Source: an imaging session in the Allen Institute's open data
# Visual cortex in a mouse that ran instead of working

This mouse had been trained to lick for water whenever a flashing picture changed. On this day, after five free rewards, it answered 2 of 338 changes. It spent most of the hour sprinting, pausing and sprinting again, covering about 680 metres, with a quiet spell at the start and a long rest in the middle.

Its lapse makes a useful experiment. The same eight pictures kept arriving, almost free of licking and reward, while the animal moved between three states. These states separate things that usually travel together: movement, and the wide pupil that marks arousal. The excitatory cells of visual cortex sided with movement. Within a second of a stop they lost, on average, half or more of their response to a picture, although the pupil was still wide. Minutes of rest, with the pupil shrunk to little more than half its width, took almost nothing more away.

## The circuit and the session

Primary visual cortex (V1) receives the eye's signals through the thalamus. Its upper layers pass them on to neighbouring areas, including the lateromedial area (LM). The cells that carry these messages are excitatory. Local inhibitory cells, and inputs that report the animal's state, set how strongly they answer.

The session followed 476 excitatory cells, some probably seen only as a dendrite, in one seven-month-old male. They carried the calcium indicator GCaMP6f and were imaged about 11 times a second. There were 220 cells in upper V1 (nominally 145 µm deep), 157 in deeper V1 (251 µm) and 99 in LM (273 µm). An "event" below means a detected jump in a cell's calcium, probably a short burst of spikes.

Each picture appeared for a quarter of a second, followed by half a second of grey, and repeated until another replaced it. About 4% of flashes were left out. The pictures were the mouse's second set, already met in six earlier sessions. Five minutes of grey screen came before and after the task, and a short film ended the session.

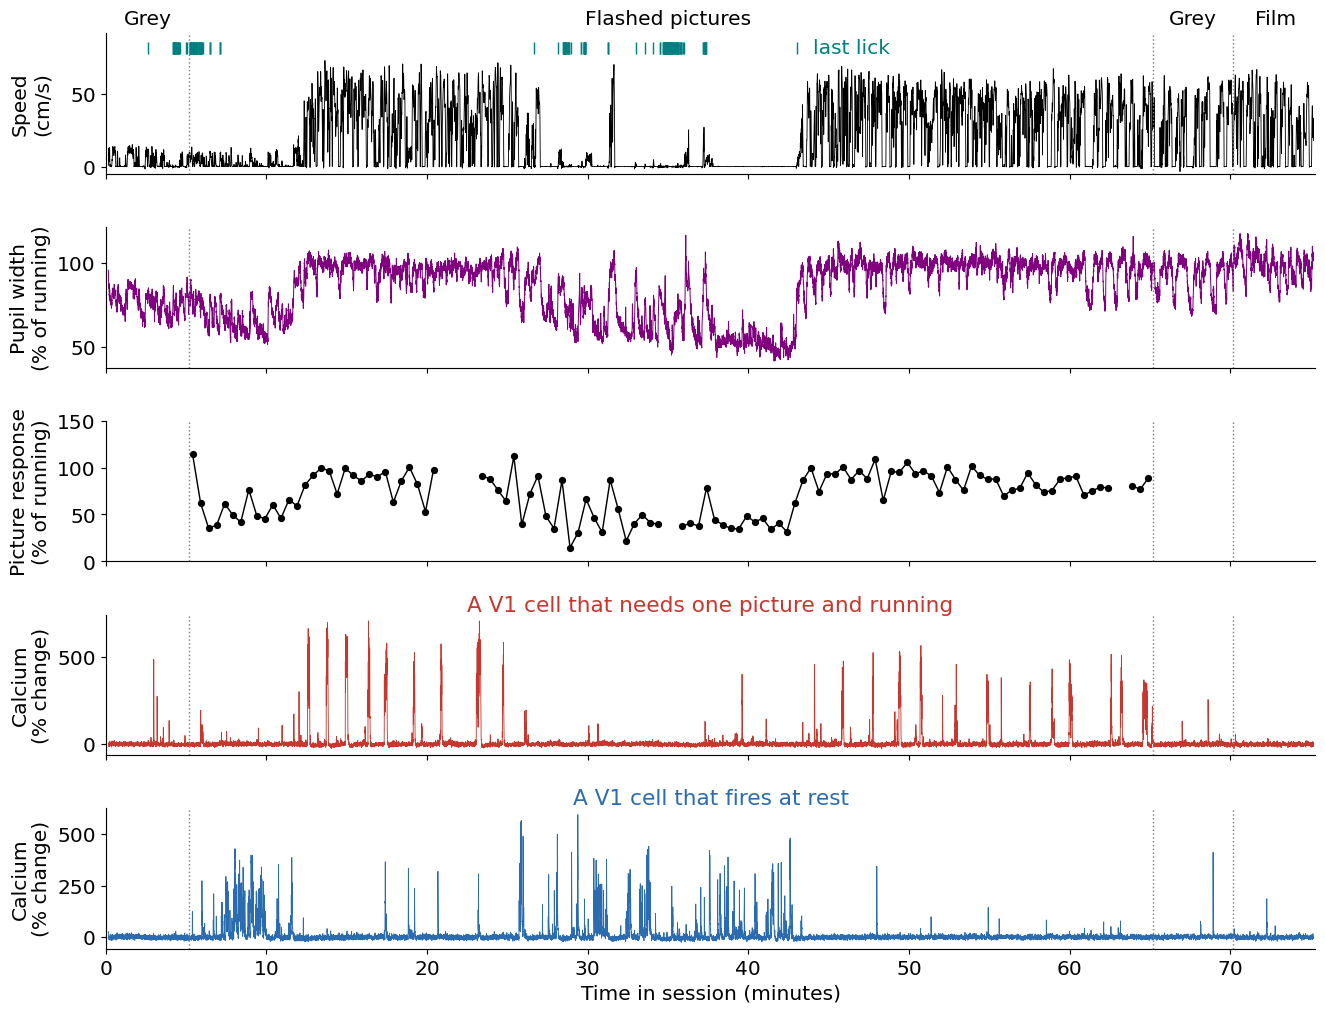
The figure shows the whole session, with licks as ticks along the top; gaps in the picture response are stretches of recording noise or licking. During **running**, the typical speed was 43 cm/s. Running was broken by **pauses**, typically about three seconds long, in which the wheel was still but the pupil kept about 91% of its running width. During **rest**, the wheel was still, the pupil was down to 57% and the eyelids had narrowed.

Pictures reliably drove 205 cells: 41% of upper V1, 42% of deeper V1 and 49% of LM. With the flash times scrambled, at most one cell passed the same test. Of the 205, 122 answered just one of the eight pictures. Some fired when a picture appeared (onset cells) and others when it vanished (offset cells).

## Movement sets the size of the response

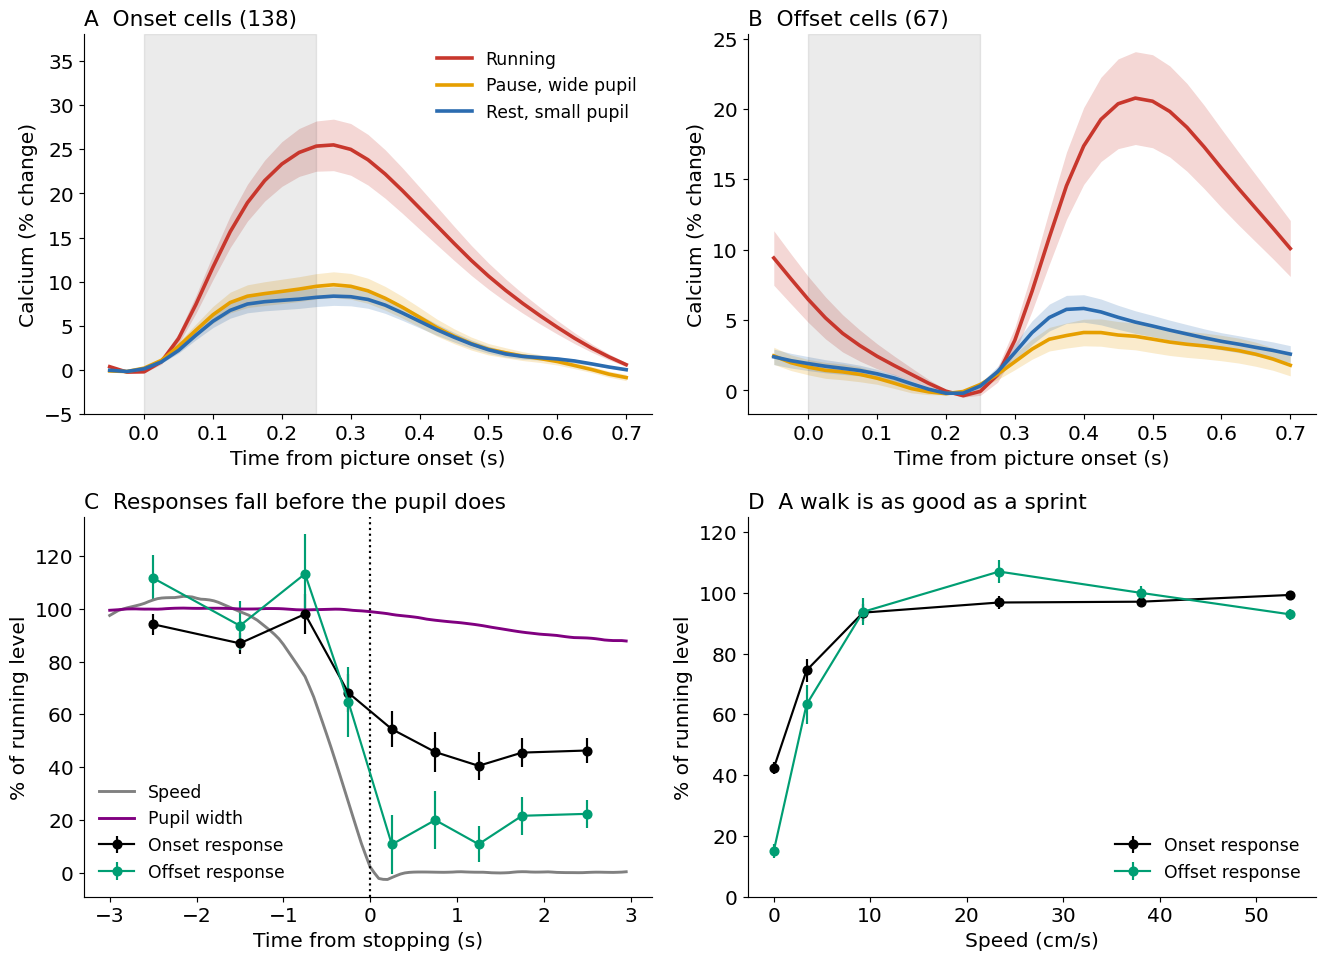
**Stopping cut responses about as much as long rest did.** Onset responses fell to 42% of their running size in pauses and to 37% at rest (panel A; grey marks the picture). Offset responses fell further, to 15% and 28% (panel B). The effect was nearly universal. Among 89 strong onset cells, picked on one half of the trials and measured on the other, 85 responded more during running than at rest.

The change was fast, and began as the mouse slowed. Across 45 clean stops, onset responses were down to about half between half a second and one second after the wheel halted. The pupil was then still at 96% of its earlier width (panel C). The change also resembled a switch more than a speedometer. Walking at 5 to 15 cm/s gave 93% of the running response, and sprinting above 45 cm/s gave 99% (panel D).

The eye does not explain this. With pupil width or gaze matched, responses in pauses were still only about half the running size. Nor does a fading recording: responses during running stayed between 94% and 102% across early, middle and late stretches of fast running. Removing all the glow from the neuropil, the mesh of fibres around each cell, left the result intact. The pupil does lag the brain, so a fast form of arousal tied to movement remains possible.

The smaller responses carried less information. A single flash's activity across all cells identified the picture, on held-out trials, 99% of the time during running, 82% in pauses and 83% at rest, against 12.5% by chance. Onset responses held up best in LM, keeping 46% of their size at rest, against 30 to 33% in V1.

That running strengthens visual responses is well known. One proposed route runs through VIP inhibitory cells, which silence other inhibitory cells and so free the excitatory ones, although that simple account fails under some visual conditions (Pakan and colleagues, 2016). Acetylcholine fibres in visual cortex carry an on-or-off signal of locomotion, much like the step seen here (Yogesh and Keller, 2024). In that study, however, stimulating them boosted layer 5 and not the upper layers. A fast movement signal acting on local inhibition or on the thalamus is the likely cause, but this session cannot name it.

**A few cells did tell a pause from a rest.** Among 211 cells active enough to compare, 116 were at least twice as active during running as at rest, and 19 showed the reverse. Cells largely kept their preference between the earlier and later parts of the session (rank correlation 0.73).

The two lowest traces in the first figure show the extremes. One upper V1 cell answered a single picture, raising its fluorescence by 129% per flash during running, by 10% at rest and hardly at all in pauses. It behaved as a detector of that picture and movement together. One deeper V1 cell produced 41 events a minute at rest, but fewer than 5 in pauses or during running. It switched on in both the early and the middle quiet spells, while its baseline brightness barely changed, so it had not simply drifted into focus. Three other V1 cells showed a similar pattern at lower rates.

The circuit may therefore hold two state signals. Movement scales the visual response of most cells, while a slower fall in arousal seems to release a small group, although narrowed eyelids also change what the resting eye sees. My guess is that these cells are held down by an inhibition that outlasts a brief pause.

## Each flash makes two waves

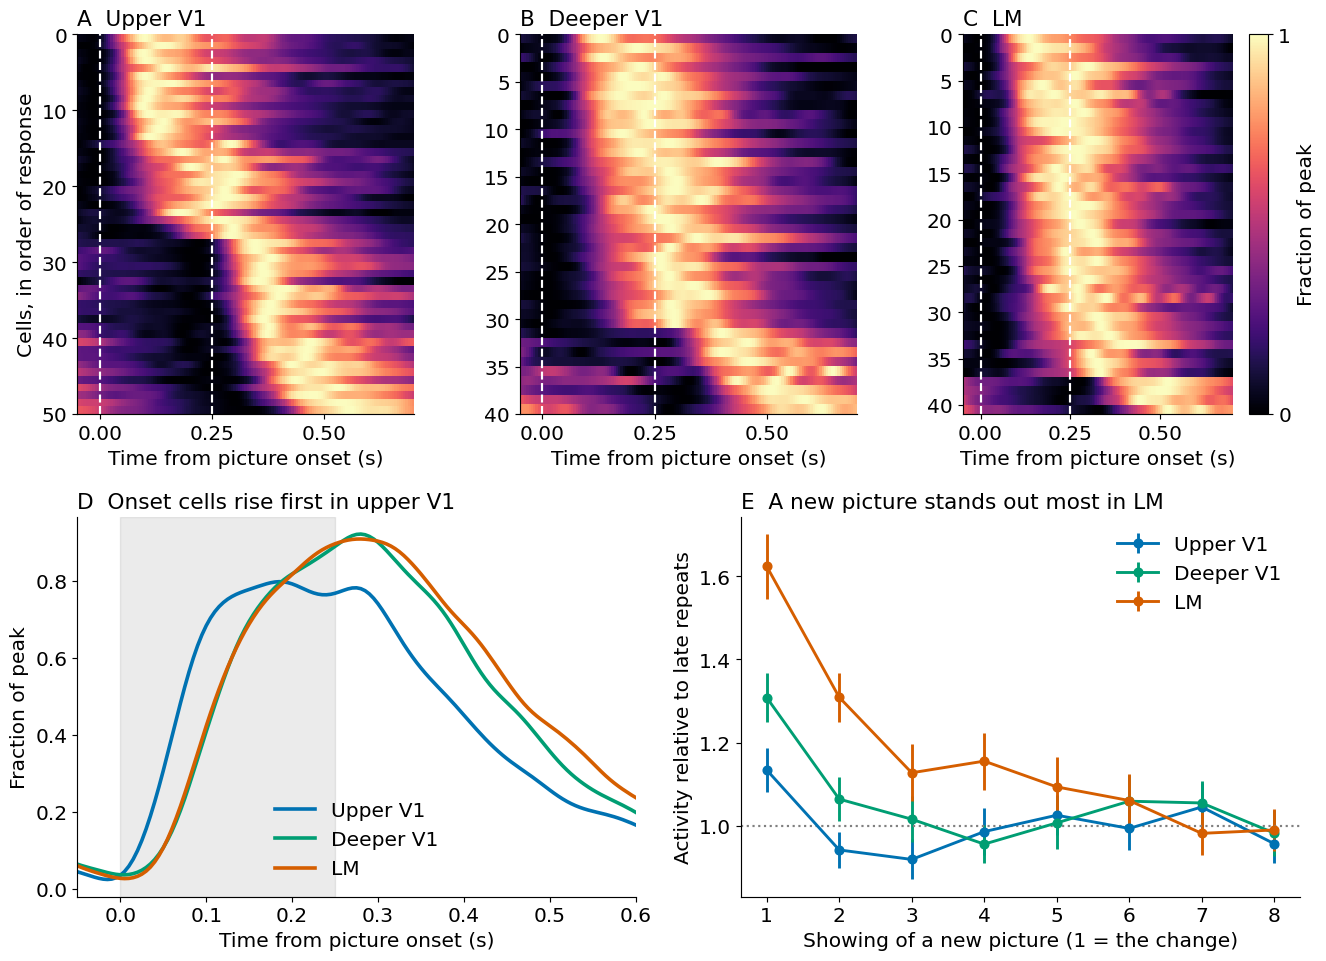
**Half of the driven cells in upper V1 answered the picture's disappearance.** Offset cells made up 43 of 90 driven cells there (48%), against 15 of 66 in deeper V1 (23%) and 9 of 49 in LM (18%). Panels A to C show the 131 clearest cells, with the picture on between the dashed lines. They form two bands with few cells between them.

Every flash had the same length, so a late response could in principle be a delayed answer to the onset. The timing argues otherwise. In upper V1, onset cells reached half their peak 65 ms after the picture appeared, and offset cells did so 65 ms after it vanished. In deeper V1 both delays were 120 ms.

Offset cells were selective too. On held-out trials their second-best picture gave about a third of the best response, much as in onset cells. A cell seldom marked both edges of the same picture, which happened in 4 of 365 effective pairings of cell and picture, though slowly fading calcium could hide a small second response. The probable mechanism is simple. When a picture gives way to grey, its dark patches brighten and its light patches darken, which resembles a flash of its negative. That drives a different set of cells. Rebound from inhibition may add to it.

A few cells broke the rule of selectivity, most strikingly two in LM. One, probably seen as a dendrite, fired at the disappearance of all eight pictures. The other fired at the appearance of one picture and at the disappearance of the other seven. Together they supplied 11% of the LM sample's events during the task, or 22% when events are weighted by size. They may pool many V1 inputs, or respond to a local change in brightness that most of the pictures share.

**Upper V1 rose first, and within each site the slower cells depended most on running.** Among onset cells, the median time to half peak was 65 ms in upper V1, 105 ms in LM and 120 ms in deeper V1 (panel D). Twelve of 27 upper V1 cells got there in under 65 ms, and none of 31 deeper cells did. The order of cells was stable between halves of the trials (rank correlation 0.93).

This is unexpected, because thalamic input arrives mainly in the middle of the cortex and is usually pictured as flowing upward. The two V1 depths were scanned at the same instant, so a clock error cannot create their difference, although absolute times are uncertain by a few tens of milliseconds. Calcium adds spikes up, so a brief volley reaches half its peak sooner than sustained firing, but the upper cells already led by about 35 ms at a fifth of their peak. Their field also held smaller, more tightly packed cell bodies, as the thalamic input layer does. It may lie closer to that input than its nominal depth suggests, so the result does not establish a reversed flow between layers.

At all three sites, the later an onset cell rose, the less of its response survived when the mouse was still (rank correlations of −0.46 to −0.53). In deeper V1 and LM, stillness left about 70% of the response at 100 ms and about 45% at 250 ms. In upper V1, even the response at 100 ms was halved. Electrical recordings have shown that locomotion shifts V1 cells from brief to sustained responses (Horrocks and colleagues, 2024). The pattern here partly fits: movement strengthened even the first volley, but did most for the later, possibly recurrent, part.

## What the previous flash leaves behind

**LM marked the changes that the mouse ignored.** Across 296 changes, the first showing of a new picture evoked more activity than late repeats of the same picture in the same state. The excess was 13% in upper V1, 31% in deeper V1 and 62% in LM (panel E above). The 95% ranges were 3 to 24%, 19 to 44% and 47 to 78%. During running alone the excesses were 7%, 31% and 70%, and the upper V1 value could not be told from zero. Across 77 changes seen while still, LM showed no lead over deeper V1: both gave a noisy 30% or so.

LM also took longer to settle. It was still 33% above its late level on the second showing and 14% above on the third, whereas V1 had largely settled by the second. Forty-one of the 205 driven cells clearly preferred the first showing, and only two clearly preferred repeats. Dropping the five most active LM cells did not alter the LM result.

These responses needed neither a lick nor a reward. The new picture could also be identified from its first flash 95% of the time. The mouse's failure to respond therefore probably arose beyond these areas, perhaps in motivation, although two successful trials allow no comparison between hits and misses.

The likely mechanism is adaptation: synapses used by one picture weaken with repetition, and the loss compounds from stage to stage. An omitted flash gives synapses extra time to recover, and it did raise the next response, by roughly 20%, with differences between sites too uncertain to rank. Forty-four sham changes, in which the picture stayed the same, gave no reliable excess, though a noisy value near 20% in deeper V1 leaves the LM effect the firmest.

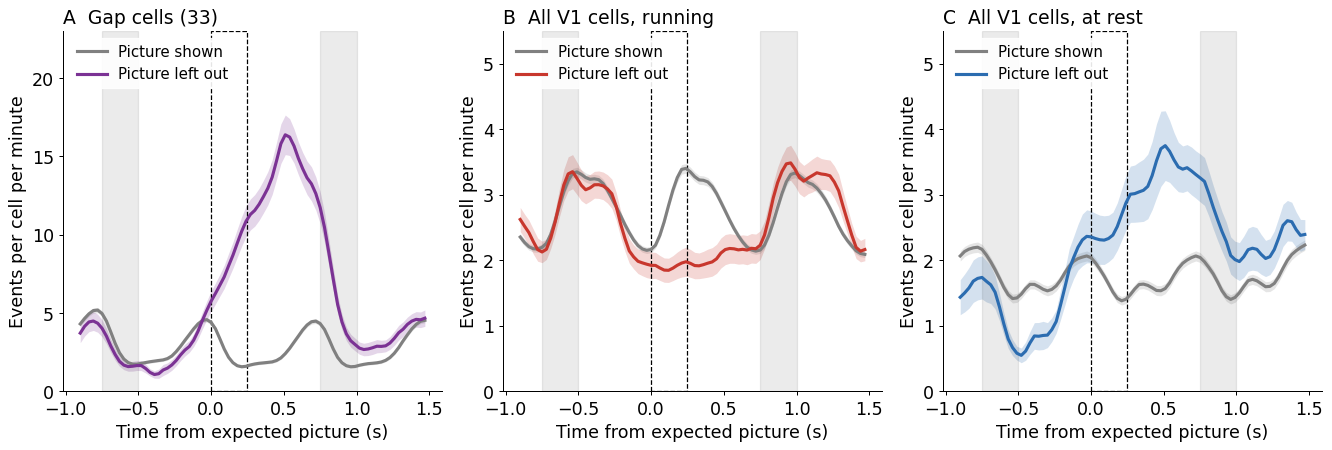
**A separate set of cells filled the gaps between pictures.** Thirty-three cells, 7% of the total and present at all three sites, became more active when a flash was left out (panel A; the dashed box marks the expected picture). Only two of them were also driven by pictures. On held-out trials, cells of this kind produced 11 to 16 events a minute during omissions, against about 2.5 during ordinary flashes.

They look like detectors of a broken expectation, but their other behaviour suggests something plainer. Thirty of the 33 already climbed during ordinary grey intervals, on average from 1.7 to 4.3 events a minute, until the next picture cut them off. An omission let that climb continue. They were also about twice as active during the long grey screens, when no picture was due, as during the task (7.2 against 3.3 events a minute). Picture-driven cells did the opposite.

These gap cells are probably inhibited by pictures and released by grey. Their omission activity exceeded their steady grey level, so rebound or some expectation may contribute. Similar ramps are known in VIP cells and were rare among excitatory cells in the same study (Garrett and colleagues, 2020). Electrical recordings in this task likewise found ramps in visual cortex that run straight through the moment of omission (Nitzan and Buzsáki, 2025).

The net effect of a missing picture on V1 depended on state. During running, an omission lowered the average rate from 2.9 to 2.0 events per cell per minute (panel B). At rest, it raised the rate from 1.7 to 3.1 (panel C), and the neuropil showed the same reversal. The gap cells supplied more than half of this rise. They answered omissions about as strongly at rest as during running, while responses to pictures shrank, so the balance tipped their way.

The resting rise is less secure than the other findings. It rests on 35 omissions, and the dip before the omission in panel C shows how far so small a sample can stray. The five omissions in the early quiet spell showed no rise. Counting only large calcium jumps, with all neuropil glow removed, left a rise too small to trust, and little or none outside the gap cells.

## The film set the mouse's pace

**Running locked to the film, and cortical activity rose and fell with both.** The session ended with a 30-second clip shown ten times. On every showing the mouse ran between seconds 3 and 8, averaging 42 cm/s. On every showing after the first, it stood almost entirely still between seconds 15 and 19. Its speed profiles correlated at 0.39 between showings. Equally spaced stretches from earlier running never exceeded 0.13, so this was unlikely to be a rhythm of its own that happened to fit.

The film was a much stronger stimulus than the flashes only at first. Summed calcium activity on the first showing was nearly three times that in the task's last spell of running, but over the other nine it was only about a quarter higher. The film did reach more cells. In all, 266 followed it repeatably, including 144 of the 271 that no picture had driven. Many apparently unresponsive cells were thus capable of responding.

LM was about five times as active in the film's running passage as in its stopping passage. Since stopping alone roughly halves visual responses, some of what looks like tuning to the film may be the film steering the legs, and the legs then scaling the cortex. The film's frames were not available, so the cue for stopping is unknown. Visual motion that suggests self-movement is one guess.

## What this adds up to

In this one mouse, the identity of a picture set which excitatory cells fired, movement largely set how hard, and the preceding flashes set how much a picture stood out, above all in LM during running. Rest added little further loss of visual response but brought other cells into play. Each depth and area was a single field of view, and no inhibitory cell or modulatory fibre was recorded, so the mechanisms remain proposals. The firmest result is that the same picture, seen with nearly the same pupil a second or two apart, drew half the response or less once the mouse had stopped.

